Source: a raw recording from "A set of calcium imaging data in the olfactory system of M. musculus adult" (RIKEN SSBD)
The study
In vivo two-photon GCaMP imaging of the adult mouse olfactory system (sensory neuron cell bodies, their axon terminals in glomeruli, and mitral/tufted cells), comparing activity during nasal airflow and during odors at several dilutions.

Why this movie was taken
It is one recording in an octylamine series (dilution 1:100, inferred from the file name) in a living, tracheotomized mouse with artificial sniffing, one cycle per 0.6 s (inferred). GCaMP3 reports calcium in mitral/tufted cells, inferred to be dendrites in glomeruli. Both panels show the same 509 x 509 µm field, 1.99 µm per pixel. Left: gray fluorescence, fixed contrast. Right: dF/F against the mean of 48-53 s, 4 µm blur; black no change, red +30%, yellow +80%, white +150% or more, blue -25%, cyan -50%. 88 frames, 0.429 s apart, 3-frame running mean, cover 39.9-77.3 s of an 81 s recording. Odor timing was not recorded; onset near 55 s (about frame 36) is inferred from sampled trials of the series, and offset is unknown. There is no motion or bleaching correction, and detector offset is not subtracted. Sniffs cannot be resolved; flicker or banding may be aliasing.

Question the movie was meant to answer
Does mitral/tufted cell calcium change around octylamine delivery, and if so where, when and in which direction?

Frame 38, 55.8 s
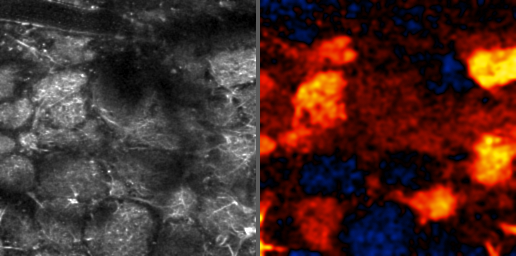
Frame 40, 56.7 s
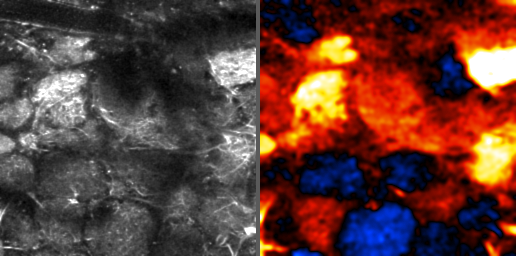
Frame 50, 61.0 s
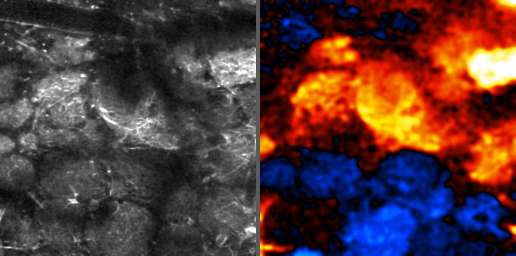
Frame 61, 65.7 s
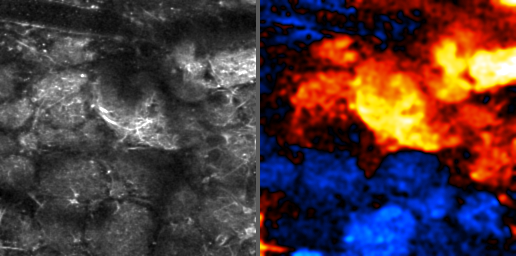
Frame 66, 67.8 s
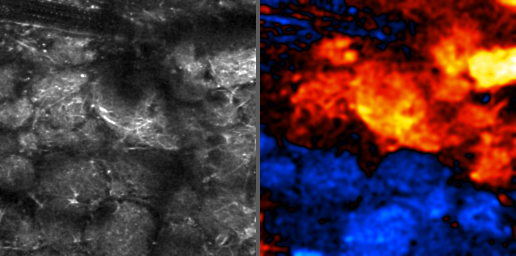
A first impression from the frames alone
The same compartment flips from suppression to strong delayed excitation, then its lobes separate. Seen: from 55.8 to 56.7 s a bordered area touching the strongest responder lies below reference. It recovers by 58.0 s, and from about 61 s a two-lobed excited region occupies nearly the same footprint, reaching about 80% by 65.7 s. After the 68 s drop the upper lobe stays brighter than the lower, and both fade by 77.3 s while the strongest responder stays high. Inference: lateral inhibition from the strong neighbor could be overtaken by slow sensory input, or inhibition could fade. The lobes may be two small glomeruli with different input. Overspill from the neighbor is unlikely, because the area rises while the neighbor declines.

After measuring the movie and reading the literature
A smell dims, then slowly brightens, one patch
When octylamine arrives, one small patch of mouse smell-center tissue dims slightly for one to two seconds and then brightens slowly for about eight seconds, in both of the two trials examined, though the dimming is weak in one of them.

What could not be tested comes first. There is no blank, other odor, other animal, z-stack, input imaging or silencing, so the cause is unknown. The tests that bear on the neighbor as source came out against it or ambiguous.

What is seen is one patch in one field, in 2 of 2 movies. At octylamine onset near 55 s the strongest glomerulus lights up. The tissue just left of it falls to -9% at 56.2 s (baseline SD 1.9%, patch chosen in the other trial), recrosses baseline at about 57.4 s and climbs to +86% at 65.7 s. The neighbor declines during that climb, so its scattered light cannot make the rise. Image shifts are at most 0.2 pixel.

The second movie repeats the rise closely (+83% at 66.1 s) and the dip in place and time (-9% at 56.2 s). But there the dip is brief and marginal: 1 of 32 overlapping pre-odor windows is as low, against 0 of 32 in the first movie, and it shrinks to -4% in gray units against the last seconds before odor. Agreement between movies, more than either size, supports the dip. Averaging three frames could blur it but not create its sign.

The lobes mostly act as one: correlation 0.99, one time course for 95% of pixel variance. After about 74 s the lower lobe does fade sooner, in both movies, and correcting for haze strengthens this. Two small glomeruli remain possible.

The best explanation (inference) is brief net suppression overtaken by slowly growing excitation. The patch is exceptional: of suppressed regions above 100 pixels, only 1 of 7 and 1 of 8 later becomes excited. Suppression is commoner far from bright responders than near them, though haze biases that comparison; and with an equal neighbor peak the patch recovered 0.6-0.75 s sooner in the second movie. A broad inhibitory process, or loss of ongoing drive, is therefore simpler than a private effect of the neighbor. All regions drop or begin to recover near 68 s, probably odor offset.

The source paper was not available. The nearest opened paper, PMC8059884, already reports slow, suppressed and biphasic signals in mitral/tufted glomeruli; PMC4219419 reports late, growing mitral responses to long odors; PMC11908152 reports glomeruli that change sign with concentration. What is left as new is this one dip-to-rise patch: an illustration of a known kind of response, not a new principle.

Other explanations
1. Two structures sharing the patch, at different depths or cell types (for instance tufted and mitral dendrites), one suppressed and one slowly excited. For: early-negative area is about half the late area; literature gives mitral cells late onset (PMC4219419). Against: one time course holds 95% of pixel variance. Likelihood 0.2; needs a z-stack.
2. Axial motion exposing another structure. For: lateral drift of up to 0.2 px appears during odor. Against: same course in both trials, no lateral jump, outlines kept. Not directly testable. Likelihood 0.07.
3. Overspill or haze from the neighbor makes the late rise. Against: opposite trends, 2 of 2 trials. Likelihood 0.03. Haze probably makes the dip look shallower and smaller.
4. Noise, baseline choice or drift makes the dip. Trial 6: rejected (0 of 32 windows; all baselines). Trial 4 alone: not rejected (1 of 32; -0.04 against the 53-55 s baseline). Likelihood for both trials together 0.05.
5. Blood-volume change. Against: starts within one or two frames in a bordered patch. No vessel measurement was made. Likelihood 0.03.
6. Two lobes as two glomeruli with different input. For: lower lobe fades sooner after 74 s in 2 of 2 trials and haze correction strengthens it. Against: 0.99 correlation until then. Likelihood 0.25. This is a question of anatomy and can hold together with the best explanation.

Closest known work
Nearest opened: PMC8059884 (passages): glutamate and calcium imaging on mouse mitral/tufted dendrites in glomeruli; slow 'facilitating' rises, pure suppression in 7.2% and biphasic (excited and suppressed) glutamate responses in 3.5% of glomerulus-odor pairs. Same: structure and response kinds. Left as new: only this instance, a dip then about eight seconds of rise in one glomerular patch under a longer odor; the passages read do not state the order of the two phases.
PMC4219419 (opened, passages): 15 s odor; mitral somata start at 0.5-2 s or later, some growing throughout; tufted cells fast. Different: somata, not a glomerular sign change.
PMC11908152 (opened, passages): mitral/tufted glomeruli suppressed at low and excited at high concentration; model of input plus inter-glomerular inhibition. Different: across concentrations, not within a trial.
PMC12236928 (opened, passages): early glomeruli drive output, later ones are inhibited; timescale under a sniff.
PMC6597857 (opened, passages): sparse inhalation-linked suppression; its reference list includes short axon cells giving biphasic inhibition-excitation in external tufted cells (Liu 2013, not opened).
PMC5890244 (abstract only): temporally diverse excitatory and inhibitory responses in sister cells of one glomerulus.

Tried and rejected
Fully independent lobes: rejected up to about 74 s. My earlier reading that haze explains the final divergence: rejected, since haze subtraction strengthens it. Late rise as overspill: rejected by opposite trends. Suppression concentrated around strong responders: not found, opposite trend, with haze as a confound. Lateral motion: at most 0.2 px. Pre-odor controls: trial 6 clear, trial 4 marginal. Could processing have made it? A 3-frame running mean blurs timing by about one frame and can shrink a short dip but cannot change sign; 4 um blur and near-neighbor light add positive signal; the 48-53 s reference matters little in trial 6 and much in trial 4. The undisclosed detector offset changes size, not sign. The excerpt omits the first 39.9 s, so rarer spontaneous dips could be missed. Unaveraged frames were not available. Sizes come from the decoded colour panel (median residual 0.64 of 255 levels), which clips at 150%, so the neighbor was followed in the gray panel. The early map correlation of 0.99 between trials and the early-late correlation of about -0.8 are dominated by the neighbor's gradient and are not counted.

